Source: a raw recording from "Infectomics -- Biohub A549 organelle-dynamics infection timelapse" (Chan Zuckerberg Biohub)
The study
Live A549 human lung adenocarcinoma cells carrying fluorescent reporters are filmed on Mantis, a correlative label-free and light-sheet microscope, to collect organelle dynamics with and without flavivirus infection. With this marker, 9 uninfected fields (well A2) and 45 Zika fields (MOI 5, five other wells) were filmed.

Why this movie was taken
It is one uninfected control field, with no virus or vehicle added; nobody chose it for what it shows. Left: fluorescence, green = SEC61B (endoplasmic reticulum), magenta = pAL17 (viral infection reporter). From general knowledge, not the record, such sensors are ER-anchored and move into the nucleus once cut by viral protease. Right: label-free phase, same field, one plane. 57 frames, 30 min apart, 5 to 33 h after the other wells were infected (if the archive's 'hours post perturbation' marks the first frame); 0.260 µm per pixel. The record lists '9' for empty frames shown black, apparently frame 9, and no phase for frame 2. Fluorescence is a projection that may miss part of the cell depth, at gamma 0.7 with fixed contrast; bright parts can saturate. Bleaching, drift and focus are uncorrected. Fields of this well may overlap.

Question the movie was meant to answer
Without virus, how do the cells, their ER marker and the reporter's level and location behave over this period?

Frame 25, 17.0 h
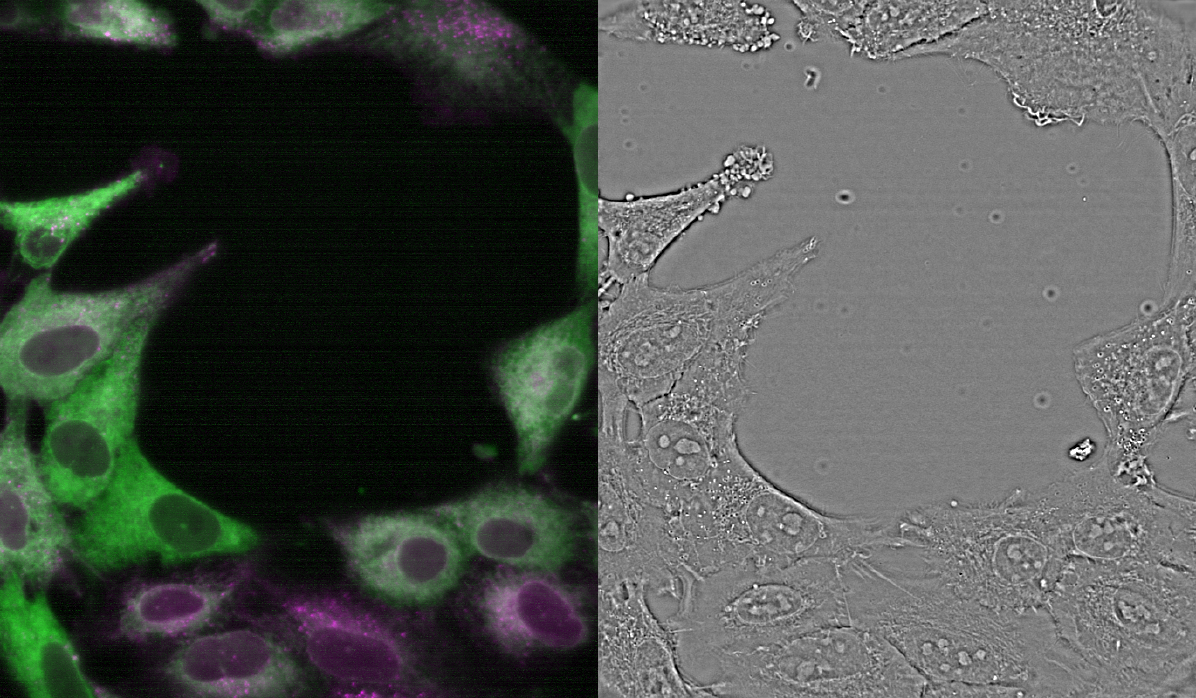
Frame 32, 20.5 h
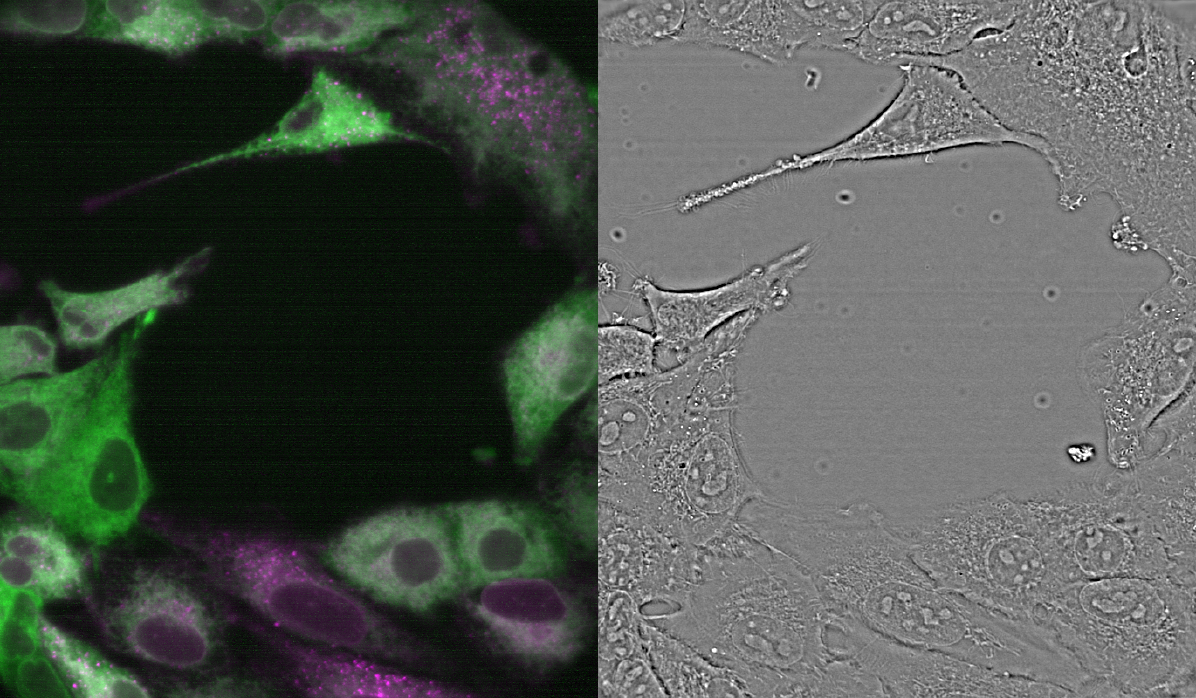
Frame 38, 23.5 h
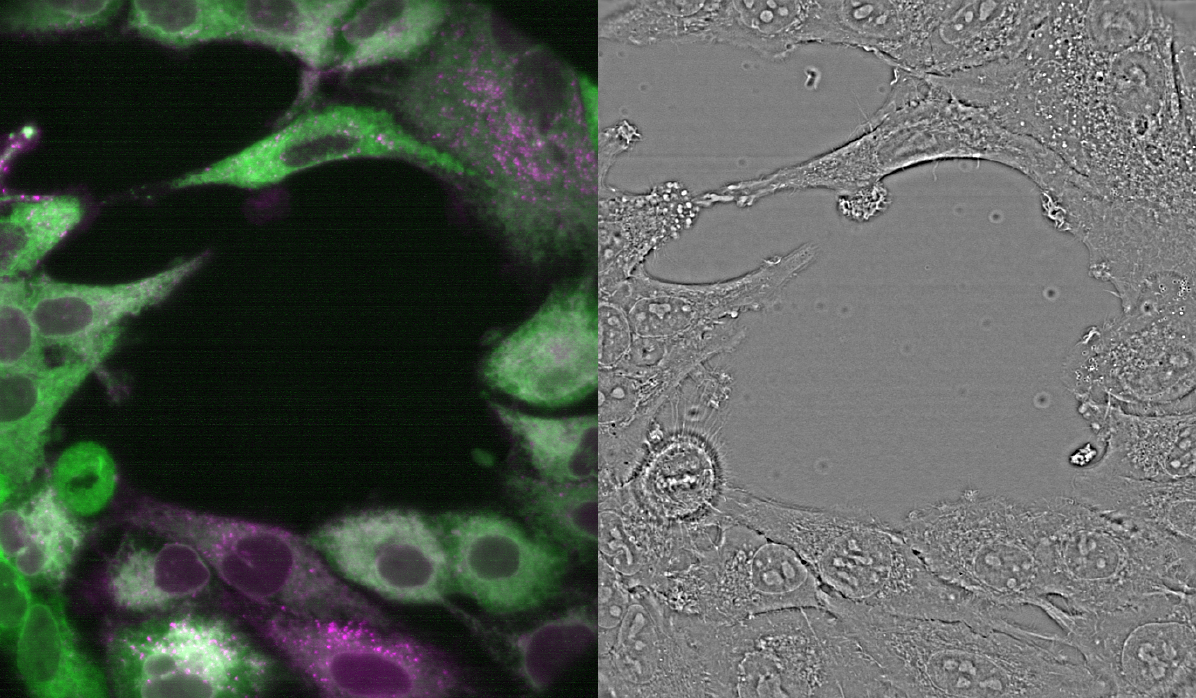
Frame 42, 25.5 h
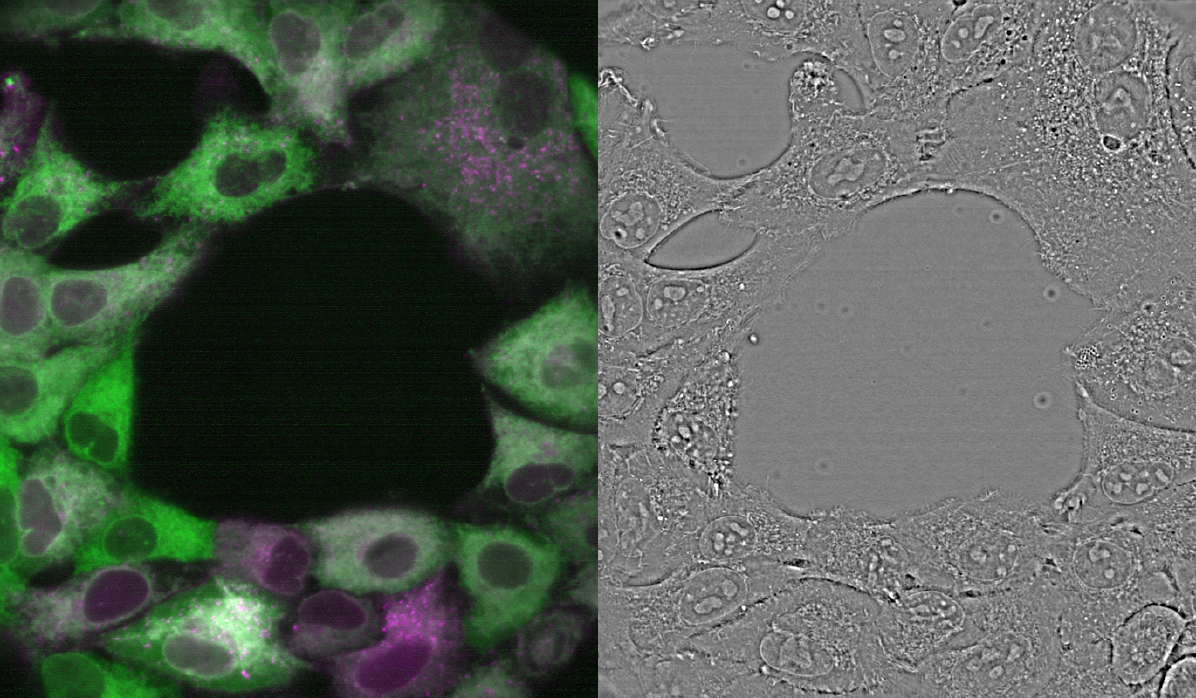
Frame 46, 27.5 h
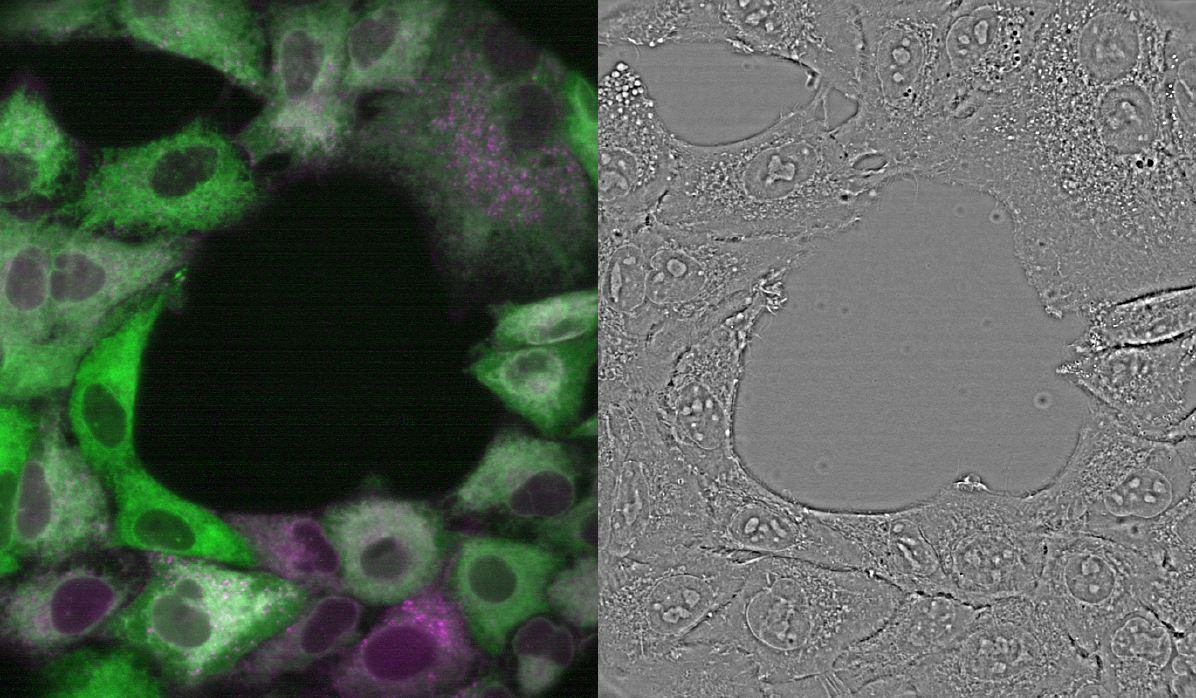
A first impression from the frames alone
Late arrivals are much brighter than residents, a natural test for imaging-induced dimming. Seen: long-resident cells, such as the upright cell and its daughters, become paler and lose obvious pAL17 puncta between about 13 and 17 h. Two cells entering later are strongly bright in both SEC61B and pAL17 puncta. The notes leave bleaching, synthesis and dilution unresolved. Inference: a culture-wide fall in synthesis should dim entrants as well, whereas bleaching restricted to the illuminated field would spare them. Expression varies widely between cells and some entrants are not bright, so two examples are only suggestive. If true, much of the pAL17 fall in controls, including fewer visible puncta, is caused by the measurement.

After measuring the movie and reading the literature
Bright late-arriving cells are exceptions, not the rule
Two cells that enter this uninfected field late really are unusually bright and spotted, but in none of five control movies are newly arrived cells on average clearly brighter than residents in either marker, and they too have lost most reporter spots, so they do not show that imaging caused most of the dimming.

The deciding tests, never-lit positions filmed only at the end and a map of where the light falls, cannot be run on these movies. What can be tested is whether cells arriving late are brighter than residents, as expected if imaging dims the residents.

The two named cells are real. At frames 38-44 and 54-57 they lie at or above the 91st percentile of same-time patches in SEC61B, pAL17 and pAL17 spots, although edges are imaged dimmer. But the bottom cell was at the border by about 19-20 h and was brightest some 9-15 frames later, and both peaks coincide with rises in all five control movies.

As a class, late arrivals are not bright. I traced patches back by optical flow in five control movies covering three independent areas of one well. Matched for edge and time, new arrivals have 0.94 times the pAL17 and 0.95 times the SEC61B of residents. In 0 of 5 movies are they clearly brighter in either. Spots are 1.12 times, interval including one, clear only in main. Free-edge entrants have dimmed as well: spots from 0.181 at frame 8 to 0.077 at frames 34-57, pAL17 from 0.177 to 0.120. By the reader's own criterion the general claim fails, though division dilution was not corrected.

SEC61B also rises after about frame 27 in five of five movies under continued imaging, and traced patches in twice-imaged ground dim no faster than those imaged once.

Several measurements go the other way. Free-edge entrants were spotted more often than residents at frames 22-40 (64 v 45%, 51 v 33%, 39 v 23%) and slightly at the end, while entrants through already imaged edges were not at frames 22-40. Edge-to-interior spot density rose in four of five movies, pAL17 in five. Untraced SEC61B fell more in overlaps in four of four movies. One detached fragment lost 4-5% of its pAL17 per frame over frames 23-37, but about 0.9% of its SEC61B. One large entrant lost half its spot contrast after frame 36. A share of pAL17 spot loss from bleaching therefore remains possible; natural clearance would look alike.

My reading, inferred: most of the decline is culture-wide or caused by light spilling beyond the frame, and the two cells are strong expressors. Projection and cell thickness may exaggerate them. The record gives no light dose and has no paper. The nearest work opened, PMC7871415, already treats bleaching confounded by synthesis; only the entrant comparison was not found in print, and it is null on average.

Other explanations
1. Bleaching confined to the imaged field causes most of the fall in both markers (about 12%). For: the 2 named cells; untraced overlap contrast in SEC61B, 0.41-0.58 v 0.64-0.83 at frames 20-26 (4 of 4 movies, 2 independent pairs). Against: contrast absent when patches are traced; average entrant no brighter; SEC61B rises later.
2. Bleaching erodes mainly slowly replaced pAL17 spots while synthesis holds the diffuse signal (about 40% as a partial contributor; compatible with the main reading). For: free-edge spot excess; edge enrichment; a large spot-rich cell entering at the top at about frame 24 drops in spot contrast from 0.164 (frame 36) to 0.079 (57) while median pAL17 goes 0.145 to 0.115 (1 cell); fragment's pAL17 loss (1 object). Against: no spot effect of double imaging (0.97 [0.81-1.15]); pooled matched excess includes 1; entrants at the end are mostly unspotted; natural clearance looks the same.
3. Light reaches cells beyond the frame (about 25%). It would hide residence and dose effects alike; untestable here.
4. Lasting expression differences explain the two named cells (about 80% as contributor): 90th-percentile patches are about twice the median at all times. Their history before entry is unknown.
5. Common brightness steps contribute a little: rises at frames 36-40 and 55-57, and background steps near frames 11-13 and 30-31, in all five controls.

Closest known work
Nearest opened: PMC7871415 (passages read), bleach-correction methods. Same problem: it says simple-ratio correction goes wrong when intensity changes through GFP synthesis. Different: no comparison of cells entering the field with resident cells. What is left as new is only that comparison, and it came out null on average.
PMC9640912 (passages read): FlavER protease reporter with ER marker, 20 h, mock and dengue-infected U2OS cells; normalises reporter to ER signal; no bleaching or entrant analysis in the passages read.
Not opened, openings only: PMC3931630 (fluorescent tags in lysosomes can be released, degraded or quenched), PMC9385206 (RFP resists lysosomal degradation and accumulates), PMC3415426 (bleaching during image capture in FRAP). Leads for what stable red spots may be, not tests.
A search for the entrant-versus-resident comparison found nothing closer.

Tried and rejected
- Untraced overlap v single-strip contrast for SEC61B: 4 of 4 movies looked dose-dependent, not reproduced on traced patches; cell turnover is the likely but unproven reason.
- Edge-band v interior: free-edge/interior spot ratio from 0.64-0.85 early to 0.66-3.3 late; a few cells dominate and edges receive less light. Free-edge spot density itself still falls 84-98%.
- The Zika field was not used: reporter relocates, cells die, frame 29 is blank.
- Raw-data limits: the fluorescence is a projection that may miss cell depth, so rounding, thickness and focus alter brightness; gamma and 8-bit clipping affect the brightest early pixels (up to about 6% of foreground at full scale in SEC61B at frame 1), which makes early falls underestimates; fixed contrast does not create them. Projection or thickness could inflate the two named cells, since the bottom cell is compact when brightest.
- Method limits: flow tracing is not cell tracking; 26-38% of traces were lost and dropped; residents include daughters, so division dilution is not corrected; patches in one cell are not independent; circles for the named cells were placed by hand; unopened fields may overlap these.
- All tool calls are used; no further test could be run.

